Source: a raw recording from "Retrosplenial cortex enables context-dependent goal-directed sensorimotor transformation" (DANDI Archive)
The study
Thirsty head-fixed mice learn to lick for water within 1 s of a 3 ms whisker deflection, but only while one of two background noises plays (alternating every 20 trials); licking after a 10 ms tone is always rewarded. The authors ask how context changes the flow of cortical activity from sensation to movement.

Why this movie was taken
One of many recordings, not chosen for what it shows; a calcium-insensitive control. Awake female mouse PB192, left dorsal cortex imaged through the cleared skull; single cells are not resolved. The marker is GFP (line inferred): changes reflect blood, movement or stray light, not calcium. One grey panel of dF/F, -3.7% (black) to +4.4% (white), minus each pixel's 25th percentile in the clip; no haemodynamic or motion correction. Anterior right, lateral up, midline along the bottom; the top right corner is outside the brain and can flicker. 200 frames, 0 to 29.85 s, each averaging 15 raw frames (0.15 s), lightly smoothed, enlarged 2x; original pixels 27.8 µm. Pink noise (whisker not rewarded). Events: whisker deflections at 2.9 and 13.2 s, no lick response; tone at 22.3 s, first lick about 23.0 s, water. Other movements are not listed.

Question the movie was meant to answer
Without a calcium sensor, does brightness change across the cortex, where, and is any change timed to the stimuli or licking?

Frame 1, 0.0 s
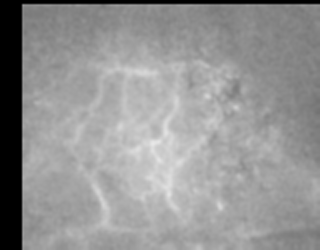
In this mouse, neurons, blood vessels and blood share one optical path through the dorsal cortex. The tissue probably carries GFP in many cells, and GFP does not report calcium, so spiking cannot brighten it directly. Haemoglobin in pial arteries, veins and the capillary bed absorbs both the excitation light and GFP's emission. More blood therefore darkens the cortex and less blood brightens it. In other work, active cortex dilates its arterioles within about a second, and arousal and movement change blood volume across the whole hemisphere. The recording asks whether such changes, or brain movement, follow two unrewarded whisker deflections or the later rewarded tone and licking.

At the start, before any stimulus, the branching surface vessels of central and posterior cortex stand out brighter than the surrounding parenchyma, which is itself modestly above its own low baseline. These vessels probably hold less blood, or have a narrower calibre, than at their darker moments in the clip; the frame cannot separate arteries from veins. Small bright and dark patches lie side by side in the anterolateral cortex, suggesting slight brain displacement against fixed structure. No sensory area stands out, so the mouse begins in a vascular and postural state, not an evoked one.

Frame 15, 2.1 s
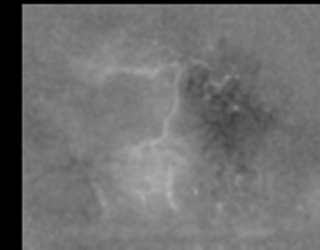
Blood volume probably rises in one cortical territory after another, all before the first whisker deflection, so neither local darkening is stimulus-evoked. After a brief brightening at 0.3 s, lateral central cortex, between the whisker S1 and S2 positions, darkens from 0.8 s and is darkest near 1.2-1.4 s. A fine vessel there that began brighter than the parenchyma turns darker than it, as expected if an arteriole dilates and its capillary bed fills.

That patch no longer stands out by 2.1 s and its lateral vessel is bright again, although the tissue stays 1.5-2% below its level at 0.3 s because the whole hemisphere has dimmed. A second territory, between tongue/jaw S1 and M1 in anterolateral cortex, has meanwhile darkened between 1.7 and 2.1 s, with fine dark branches running through it. Medial central cortex stays relatively bright.

Spontaneous whisking and then jaw or face movement could have recruited these areas just beforehand, but behaviour is not shown. The smooth, area-sized patches argue against displacement alone, although the sub-second changes are quick for blood volume, so movement may contribute.

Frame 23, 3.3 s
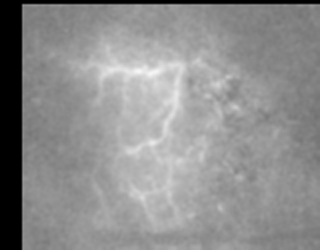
Blood volume in the anterolateral tongue and jaw territory probably peaks at 2.2-2.5 s, when that tissue is darkest and the rest of the hemisphere is also dim. It then falls, and the patch is already lightening by 2.7 s, so its recovery begins before the whisker deflection.

The hemisphere then brightens most steeply between 2.9 and 3.1 s, around the deflection, and stays bright at 3.3 s. The recovering anterolateral tissue and lateral cortex rise most, by 2-2.5% in about half a second; the branching surface vessels stand out and keep their course, as expected if they hold less blood. Cortex along the midline rises least and so looks like a dark band, although it does not itself darken. Evoked arteriole dilation is an unlikely cause: it would be slower and would darken the tissue.

The change reaches medial as well as lateral cortex, so it does not mark whisker cortex alone. A reflex body or face movement that shifts the brain or its blood is one possible cause; flavoprotein autofluorescence could add a little but would not favour vessels. With recovery already under way and only one trial, the timing could be coincidental.

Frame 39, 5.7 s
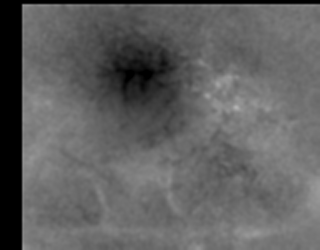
Arterioles supplying lateral central cortex probably dilate and its capillary bed fills, while medial central cortex first loses blood and then regains it. The lateral patch, plausibly whisker somatosensory cortex, starts to darken at 4.1-4.5 s between vessels that are still bright. By 5.0-5.3 s fine dark branches run through it, and by 5.7 s it has deepened and spread, and its formerly bright lateral vessel has turned dark. This reversal along a fixed course favours a change in calibre over displacement, and the branching, interconnected pattern suggests pial arteries.

Medial vessels and parenchyma brighten sharply to a maximum near 4.5 s, as expected from arteriolar constriction or drainage, then dim as the wider hemisphere darkens.

The lateral onset, 1.2-1.6 s after the whisker deflection, could fit a haemodynamic response, but is rather late for one 3 ms deflection. This territory also darkened before the stimulus, so self-generated whisking or arousal remains possible. Either way, blood alone can probably mimic a localized "response" of several percent.

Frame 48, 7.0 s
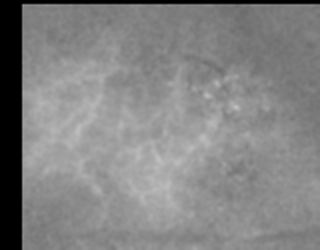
The lateral central territory loses its extra blood within about a second, probably because its arterioles constrict again and its capillary bed drains. Its dark pial branches fade in place after 5.9 s, are faint by 6.3 s and have almost gone by 6.6 s. That fixed course again favours a calibre change over displacement.

The emptying is not synchronous. As the lateral patch begins to clear, medial and posteromedial cortex and the midline still darken until about 6.0 s, a lag of only 0.15-0.3 s, and their bright vessels disappear. The midline is also the last to recover, as expected if draining vessels follow the tissue. Posterolateral vessels already brighten from 6.2 s, and by 6.9-7.0 s a bright branching network spans posterior and central cortex, while a fine curved vessel at the anterolateral border emerges dark.

Cortex along the midline brightens less than central cortex in this recovery, as it did at 3.1 s, so the rise is strongest over arterial territory. No listed stimulus occurs now, which weakens the case that the earlier brightening was whisker-evoked and favours spontaneous or movement-linked vascular fluctuations.

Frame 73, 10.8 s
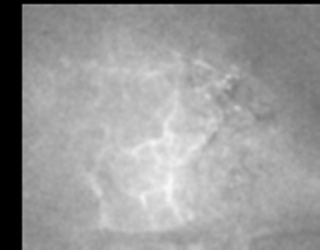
Cortex near the tongue and jaw region probably gains blood in one compact patch while medial territory stays relatively bloodless, and then much of the hemisphere empties. Vessels and parenchyma of central cortex brighten strongly by 7.7 s. By 8.2 s a round, soft-edged dark area has appeared, about 2% below its level at 7.5 s. It lies anterior to the patch of 5.7 s, nearer tongue/jaw S1 than whisker S1, and has largely faded by 9.0-9.3 s. Its vessel dims but stays brighter than the tissue around it, unlike the dark branches at 5.7 s, so this filling may lie more in capillaries and penetrating arterioles than in pial trunks.

The last whisker deflection was over 5 s earlier and whisker cortex itself dips little, so a focal sensory-like signal can arise without a listed stimulus; unlisted jaw or face movement is one possible trigger.

Lateral and medial vessels are dimmer at 9.6 s and bright again by 10.2 s, consistent with a hemisphere-wide fall in blood volume. By 10.8 s the lateral arcade fades while medial trunks stay bright. A dark edge newly beside one anterior branch may be a slight brain displacement or a parallel vessel holding more blood.

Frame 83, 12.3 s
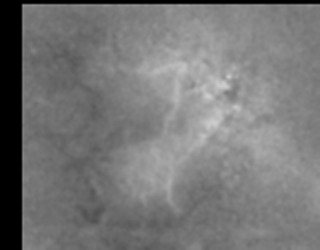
Blood volume probably rises across posterior cortex and then toward the midline, reversing the relatively bloodless state of the preceding second. Central trunks and parenchyma stay bright to about 11.6 s, and the lateral arcade that was fading at 10.8 s briefly returns at 11.3 s. Posterior and posterolateral cortex, perhaps visual areas, then darken from 11.8 s, and the deepest fall, about 2.4%, is in retrosplenial cortex beside the midline. The posteromedial vessel turns from bright to dark along a fixed course, most clearly near the midline at 12.3 s, as expected if it dilates or fills.

Filling is uneven. A medial central island stays brighter, with a crisp lateral border along a vessel branch, so neighbouring arterial territories may fill at different times; lateral central cortex just beyond that border has darkened. The dark edge beside the anterior branch softens slightly, so any displacement or local filling there may be easing.

No listed event falls in this interval; the last whisker deflection was more than 9 s earlier. Spontaneous movement or arousal is a possible driver.

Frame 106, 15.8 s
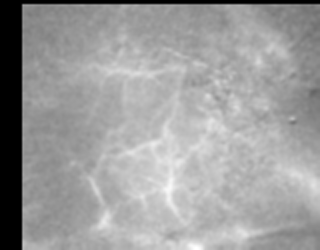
Blood probably drains from posterior and medial cortex in two phases, a gradual one that starts before the whisker deflection and an abrupt one well after it. By 12.9 s the posterior darkening is fading and fine branches outline the medial island, so the 13.2 s deflection arrives on a rising baseline. The looping pial network, probably arterial, brightens further at 13.5 s and keeps its course to 15.2 s.

Within this plateau the tongue and jaw territory, with cortex beside the lateral vessel, darkens by about 1.2% from 14.1 s, is darkest at 14.7 s and then recovers. A small filling 1-1.5 s after the deflection could be evoked, but it lies anterior to whisker S1, which hardly changes, and away from the patch that followed the first deflection. Unlisted jaw movement is at least as likely.

Between 15.2 and 15.8 s the whole hemisphere brightens. A medial trunk and the posteromedial vessel, dark at 12.3 s, now stand out, as does the midline, so veins may also be emptying. Paired bright and dark edges appear along the midline and at an anterior spot from about 15.7 s, with changed anterolateral speckle, so the brain also shifted. An unlisted body movement is plausible; 2.6 s is too late for a direct whisker response.

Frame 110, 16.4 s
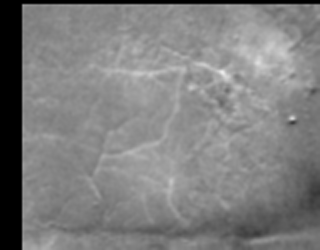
The veins and sinus along the midline probably refill within half a second, or a brain movement mimics this. The hemisphere-wide brightening peaks at 15.9 s. The midline then falls by about 3%, and retrosplenial and anteromedial frontal cortex swing from bright to dark by 16.4 s, while the bright patch where the posteromedial vessel meets the midline disappears. Lateral cortex falls by only about 0.5%, so the change is concentrated near the sinus.

The vessel lines have become thin and crisp, and only partly retrace the broad bright network of 13.5-15.2 s, now joining the posteromedial vessel. They are probably in part edges of a shifted vessel pattern, so they do not show whether pial arteries remain narrow. The fine anterolateral vessel that was dark at 7.0 s brightens from 16.2 s, which could likewise be an edge.

The midline swing is fast for arteriolar dilation; a body movement that changes venous pressure is a plausible guess. The paired edges at the anterior spot persist, so the brain probably remains shifted, and simple return to position does not explain the reversal; tilt or defocus could still contribute. No listed event occurs here, three seconds after the deflection.

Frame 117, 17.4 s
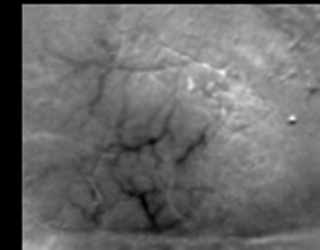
Pial arteries of medial and central cortex are probably dilating and filling with blood. A faintly bright branch near the midline begins to turn dark by 16.8 s, followed by a whole branching tree. By 17.4 s its trunk nears the bottom of the display range (-3.7%), and finer posterolateral branches have joined. The parenchyma between them darkens more slowly and diffusely, as expected if capillary beds fill behind the arterioles. The tree largely retraces the network that was bright at 13.5-15.2 s, so the same vessels have changed from relatively empty to full, which supports reading them as arteries.

The medial trunk and a thin line beside the central branch stay faintly bright. They may be veins not yet receiving the extra blood, or edges of the shifted brain, whose anterior paired edges are still strong.

At 16.9-17.0 s the midline and medial frontal cortex dip by almost 2% and recover within 0.15 s each way. That flicker is too fast for vessel calibre and probably marks a brief movement. Vessel darkening started before it, about 1 s after the brightening at 15.2-15.9 s, a plausible delay for dilation after movement or arousal. No listed event occurs here, so blood alone can produce this large regional signal.

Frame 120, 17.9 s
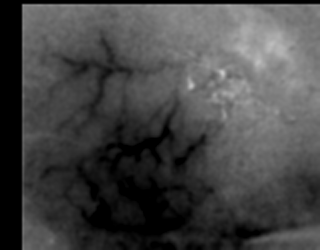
Arterioles probably dilate further, their capillary beds fill and the sagittal sinus fills with them, now with a likely brain movement superimposed. The branching tree in medial and central cortex deepens moderately to 17.6 s. It then darkens quickly, and by 17.9 s much of the medial territory, parenchyma included, has reached the display floor, which exaggerates the widening of its trunks. The midline darkens from about -1% to near the floor over the same 0.5 s, so venous outflow probably rises almost with the arterial supply. A posterolateral tree darkens along its fixed branches too, while anterolateral cortex stays comparatively bright, so filling remains regional.

The anterior paired edges, held since about 15.8 s, lose most of their contrast between 17.6 and 17.9 s, so the brain probably slides back. Vessel darkening began earlier and lacks matching bright edges, so displacement alone cannot explain it; the body movement behind the shift may also raise blood volume.

The bright medial and posteromedial lines fade with those edges, which favours displacement edges for at least part of them. No listed event occurs here, four seconds before the tone.

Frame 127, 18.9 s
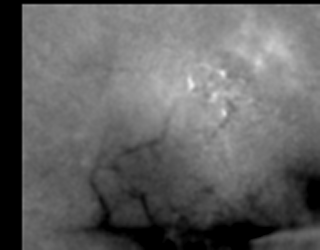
Pial arterioles probably constrict again and the capillary beds behind them drain, while blood lingers in vessels nearer the midline and in the sinus. The posterolateral tree fades in place from 18.0 s and has almost gone by 18.8 s. The medial trunk thins more slowly and is still faintly dark at 18.9 s; part of its apparent thinning is simply recovery from the display floor. Parenchyma brightens alongside, so emptying spreads broadly but finishes later medially.

As the branching trees fade, two sparsely branched dark vessels remain, running into a midline band that stays near the floor. They differ in history. The posteromedial one was only weakly dark while the tree was at its peak and darkens as the tree fades, so it is probably a vein draining into the sagittal sinus, which would fit blood leaving arterioles before veins. Its shorter anterior neighbour retraces the trunk that darkened at 17.4 s, so it is more likely an artery that is still dilated. Medial frontal cortex darkens against the general trend, so it may fill late.

Fixed vessel courses argue against displacement as the main cause, although a dark edge beside an anterior bright spot hints at a small remaining shift. No listed event occurs here, so this large recovery of several percent needs neither stimulus nor calcium.

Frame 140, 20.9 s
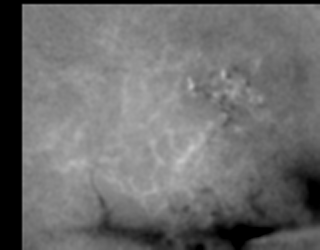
Arterioles across posterior and central cortex probably constrict beyond mere recovery, leaving the tissue relatively poor in blood before the tone. The remaining dark branches fade by 19.5 s, including the medial trunk beside the midline. Bright pial branches then emerge laterally and posteriorly, and the medial arcade follows by 20.3-20.6 s, so emptying again finishes later near the midline. The network is already dimming slightly at 20.9 s.

One posteromedial vessel stays dark and only thins, still joining a midline band that has barely left the display floor, as expected of a vein draining into the sagittal sinus. It keeps its blood for seconds after the arterial trunk beside it has emptied, and bright and dark vessels side by side support mixed arteries and veins.

The tongue and jaw territory loses about 1% from 19.5 to 19.8 s and recovers only in part, perhaps a small refilling. A bright patch at the extreme anterolateral corner also fades after 20.3 s, but it lies at or beyond the edge of the brain and probably reports light or face movement rather than cortical blood. Medial frontal cortex stays dark. With no listed event here, the tone will meet a baseline that is uneven and still changing.

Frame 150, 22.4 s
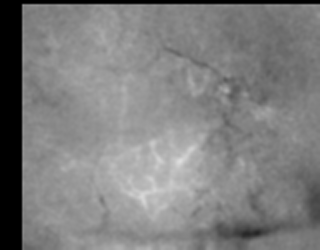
Blood probably fills the anterolateral territory around tongue/jaw S1 and M1, then leaves it within about a second, all essentially before the tone. Parenchyma and fine branches there darken together from about 21.0 s, peak near 21.6 s at roughly 2% below their earlier level, and clear by 22.4 s. The long vessel along the lateral border darkens most clearly at 21.6-22.1 s and stays dark after the tissue recovers. That lag suggests a vein carrying blood away, although a slowly constricting artery would look similar; a vessel near this border was also dark at 7.0 s.

Medial central cortex moves the opposite way, its branching network brightening to 22.4 s as its vessels probably lose blood. The midline band and posteromedial vein lighten steadily too, the midline by about 3% in 1.5 s, consistent with the sinus emptying well before the tone. Changing anterolateral speckle hints at slight brain movement, but the smooth patch needs more than that.

The tone came only 0.1 s ago, so it cannot explain these trends. Unlisted jaw, tongue or face movement is a possible trigger.

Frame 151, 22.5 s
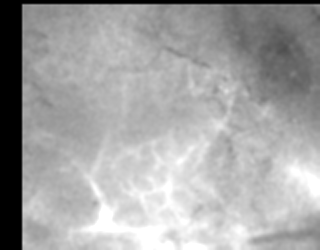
Blood is probably expelled from the sagittal sinus and its draining veins within a single 0.15 s frame, about 0.2 s after the tone and 0.5 s before the first detected lick. The posteromedial vessel, dark for several seconds and fading just before, flips along its fixed course to a bright trunk that merges with the midline, and both pass the display ceiling (+4.4%). This joint reversal strengthens its reading as a vein. Medial frontal cortex also turns from dark to very bright, a rise of about 3.5%, and extra branches appear in the central network. Tongue and jaw cortex rises by 1.5-2%.

Arteriolar constriction is too slow for this step. A tone-triggered startle or a body or orofacial movement before licking, changing venous pressure, is more plausible. The anterior spot that showed paired edges in the earlier shift shows almost none yet, so sideways displacement is not the main cause, though tilt or defocus could contribute. A broad patch at the extreme anterolateral corner looks dark mainly because everything else brightens, and it lies at or beyond the edge of the brain. The dark lateral-border vessel barely changes.

The 15.2-15.9 s brightening was similar but had no listed event, so coincidence remains possible in this single trial. Even so, a large, regionally patterned signal can appear right after a tone without a calcium sensor.

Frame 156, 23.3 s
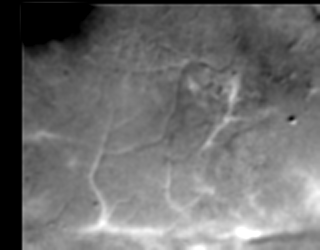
Brain movement and a non-vascular shadow now probably join the blood signal as the mouse starts licking. Before the first lick (about 23.0 s), blood probably begins returning to medial central cortex: its fine bright network peaks near 22.6 s, then fades with the parenchyma through 22.9 s, while the sinus and posteromedial vein stay bright.

The anterior spot shows faint paired edges from about 22.7 s, so the brain starts to shift just before the first detected lick; at 23.2-23.3 s the pairing more than doubles and vessel loops in lateral central cortex gain bright and dark edges. Tongue and jaw movement has probably displaced the brain. Tongue/jaw cortex also falls by over 2% between 22.9 and 23.3 s, so some of those dark edges may already be vessels filling. At the extreme anterolateral corner, at or beyond the brain's edge, a patch truly darkens from 22.6 s and then breaks into speckle, as face movement or tilt would produce.

Posterolateral cortex also goes below the display floor behind a sharp border that ignores vessel courses, starting at 23.1 s. Tissue filling would follow arterial territories; an ear or other body part blocking light is likelier. Lick-timed signal here therefore needs no calcium.

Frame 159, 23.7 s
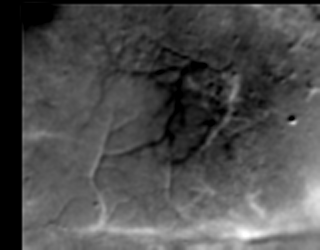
Arterioles supplying lateral central cortex around tongue/jaw S1 are probably dilating, and the tissue behind them is beginning to fill with blood, as a mouse moving its tongue and jaw would need. From 23.4 s the looping trunks and their side branches darken together along fixed courses, reaching the display floor by 23.7 s, which exaggerates their width. The parenchyma enclosed by the loop falls to about -3%. Parts of the loop retrace vessels that darkened at 17.4 s, which supports calling them arteries. The adjoining straight vessel only dims and stays bright, so it may be a vein not yet refilled. The midline and posteromedial vein also dim, consistent with venous refilling.

The anterior paired edges strengthen to about 23.6 s and then hold, so the brain is still displaced and some thin edges are movement. The enclosed tissue darkens too broadly and deeply for displacement alone.

This onset, about 1 s after the 22.5 s brightening, repeats the order seen from 15.2 to 17.4 s and fits a response to movement or arousal, but tone and licking cannot be separated in one trial. The posterolateral shadow retreats toward the corner, uncovering unremarkable cortex, as expected of an occluding body part.

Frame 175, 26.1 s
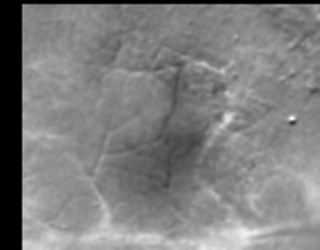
The arterioles around tongue/jaw S1 probably reach their widest at about 24.0-24.4 s, 1-1.5 s after the first lick, then constrict while their capillary beds drain. The paired edges at the anterior spot are much weaker from 24.4 to 25.4 s, suggesting the brain is back near its usual position, yet the looping trunks stay dark. This is strong evidence for blood filling rather than displacement. The parenchyma beside them darkens too, then clears first laterally. By 26.1 s a soft dark patch lingers more medially, where filling probably ends later. The adjoining straight vessel never darkens, so vein refilling at 23.7 s remains unproven.

The posterolateral shadow returns from 23.9 s, is largest at 24.0-24.2 s and is gone by 24.5 s, so its earlier retreat was only temporary and repeated body movement is likely. It overlaps the deepest darkening and reaches whisker S2, so the size of that trough is uncertain there, though the loop outlasts it.

From 25.5 s the anterior edges reappear with reversed polarity, as a brain shift in the opposite direction would produce. Some newly crisp vessel outlines may therefore be displacement. At 26.1 s much of the hemisphere brightens within one frame, by about 1% in the tongue and jaw territory, again too fast for arterioles. Licking, tone and water cannot be separated as drivers.

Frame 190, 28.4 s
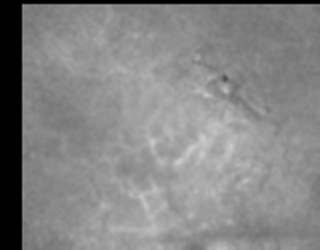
Arterioles of central cortex probably dilate briefly a second time before the tissue drains. The brain returns close to its usual position first: by 26.4 s the crisp outlines and the anterior paired edges vanish together, supporting displacement as their cause. A soft round dark patch in medial central cortex outlasts them, probably capillary filling in one arterial territory. The rest of the hemisphere brightens to a peak at 26.7-26.9 s, as if blood leaves it.

At 27.0 s the whole hemisphere dims abruptly, and by 27.3 s the lateral trunk and its side branches darken again along their old courses, so the constriction described at 26.1 s was not a simple, final recovery. The first step is fast enough for movement to contribute; the vessels, darkening in place, point to filling. The straight vessel loses its brightness then too, as does much of the midline, consistent with late venous refilling, though unproven.

The trunk fades by 27.6-27.9 s, and the patch nearly clears by 28.4 s as short, probably blood-poor pial segments brighten within and beside it. The lateral-border vessel is dark again, with a new paired spot beside it, so some local shift remains possible. No listed event marks this cycle; continued licking or arousal could drive it.

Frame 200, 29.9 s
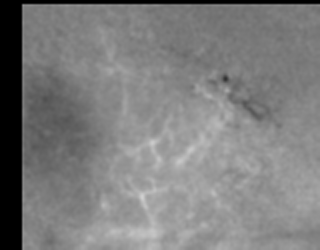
Blood probably fills posterior and posterolateral cortex, perhaps visual areas, while central cortex keeps draining. The posterior tissue darkens from 28.5 s, falls by about 1.6% to reach its lowest level by 29.1 s, holds there to about 29.6 s and is lightening by 29.9 s. Its soft border, gradual onset and faint internal mottling suggest capillary filling rather than the sharp shadow of 23.1 s, although diffuse shading from a body part cannot be excluded.

The medial patch left at 28.4 s clears, while branching central and posteromedial vessels stand out brighter along fixed courses and a fine lateral vessel joins them by 29.6 s. The posterior midline brightens slightly at the end, consistent with less blood in the sinus. The lateral-border vessel stays dark, and the paired spot beside it persists, so a small held displacement is likely.

No listed event falls here, though licking may continue. Across the clip, blood, movement and occlusion changed brightness regionally by several percent without a calcium sensor. Changes around tone and licking were large, but similar ones arose without listed events, and neither whisker deflection produced a clear, repeatable response.

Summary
Without a calcium sensor, GFP light leaves this cortex through a changing amount of blood. Dilated arterioles and filled capillaries absorb more light and darken the tissue, while constriction and drainage brighten it. Blood volume probably rose and fell by territory: between whisker S1 and S2 at 1.4 and 5.7 s, in or near tongue/jaw cortex at 2.2-2.5, 8.2, 14.7 and 21.6 s, and posterior cortex at 12.3-12.6 and 29.1-29.6 s.

Larger cycles involved much of the hemisphere. It brightened at 15.2-15.9 s, then medial and posterolateral vessel trees darkened from 16.8 s, retracing vessels that had been bright and reaching the display floor medially by 17.9 s. Arteries recovered by about 20.5 s, the sinus only by about 22 s. At 22.5 s, just after the tone, the midline and posteromedial vein brightened within one frame, probably by losing blood. Arterioles around tongue/jaw S1 then dilated, peaking at 24.0-24.4 s, with a weaker repeat at 27.3 s. Brain shifts and a posterolateral shadow, probably a body part, were superimposed around licking.

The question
The movie answers partly. That brightness changes without calcium is clear: signals of more than 2% appear across nearly all visible cortex, strongest along pial vessels, medial central cortex and the midline (4.5, 17.9, 22.5 s). Published GFP imaging likewise finds strong responses across dorsal cortex [PMC12119086]. Timing is less certain. The 22.5 s step follows the tone by 0.2 s and precedes the first lick; darkening around tongue/jaw S1, vessel edges and shadow follow licking (23.1-24.4 s), but tone, licking and water cannot be separated in one trial. In another control recording of this mouse, both responded trials show the same order, midline brightening then tongue/jaw darkening; a second mouse shows it after a tone, and a third is mixed. Similar changes at 15.2-17.9 s had no listed event. The whisker deflections gave no repeatable response: brightening at 2.9-3.1 s already under way beforehand, and a small dip in tongue/jaw cortex at 14.7 s.

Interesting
1. Brightening at 15.2-15.9 and 22.5 s was each followed about 1 s later by arteriolar darkening. Movement may first squeeze blood from veins, then arousal or local activity dilates arterioles; facial and body movements drive much spontaneous vascular signal in awake mice [PMC8802326]. Confidence is moderate for the order, low for the cause. Body video, pupil tracking and green reflectance imaging could test it; two-photon diameter measurements would show which vessels change first.

2. The posteromedial vessel darkened as the arterial tree faded, stayed dark to about 22.2 s while neighbouring branches brightened, then flipped with the midline. It is probably a vein draining into the sagittal sinus, whereas its anterior neighbour retraces the arterial tree, so lag might sort arteries from veins. Moderate confidence, since shifts also create edges. An arteriole-selective dye and flow imaging could check.

3. Small territories darkened without listed triggers, near whisker cortex at 1.4 s and near tongue/jaw cortex at 8.2 and 21.6 s. Unlisted whisking or jaw movement, spontaneous neural activity or vasomotion could drive this; confidence in any one is low. Face video and a red calcium indicator, with separate blood measurement, could distinguish them.

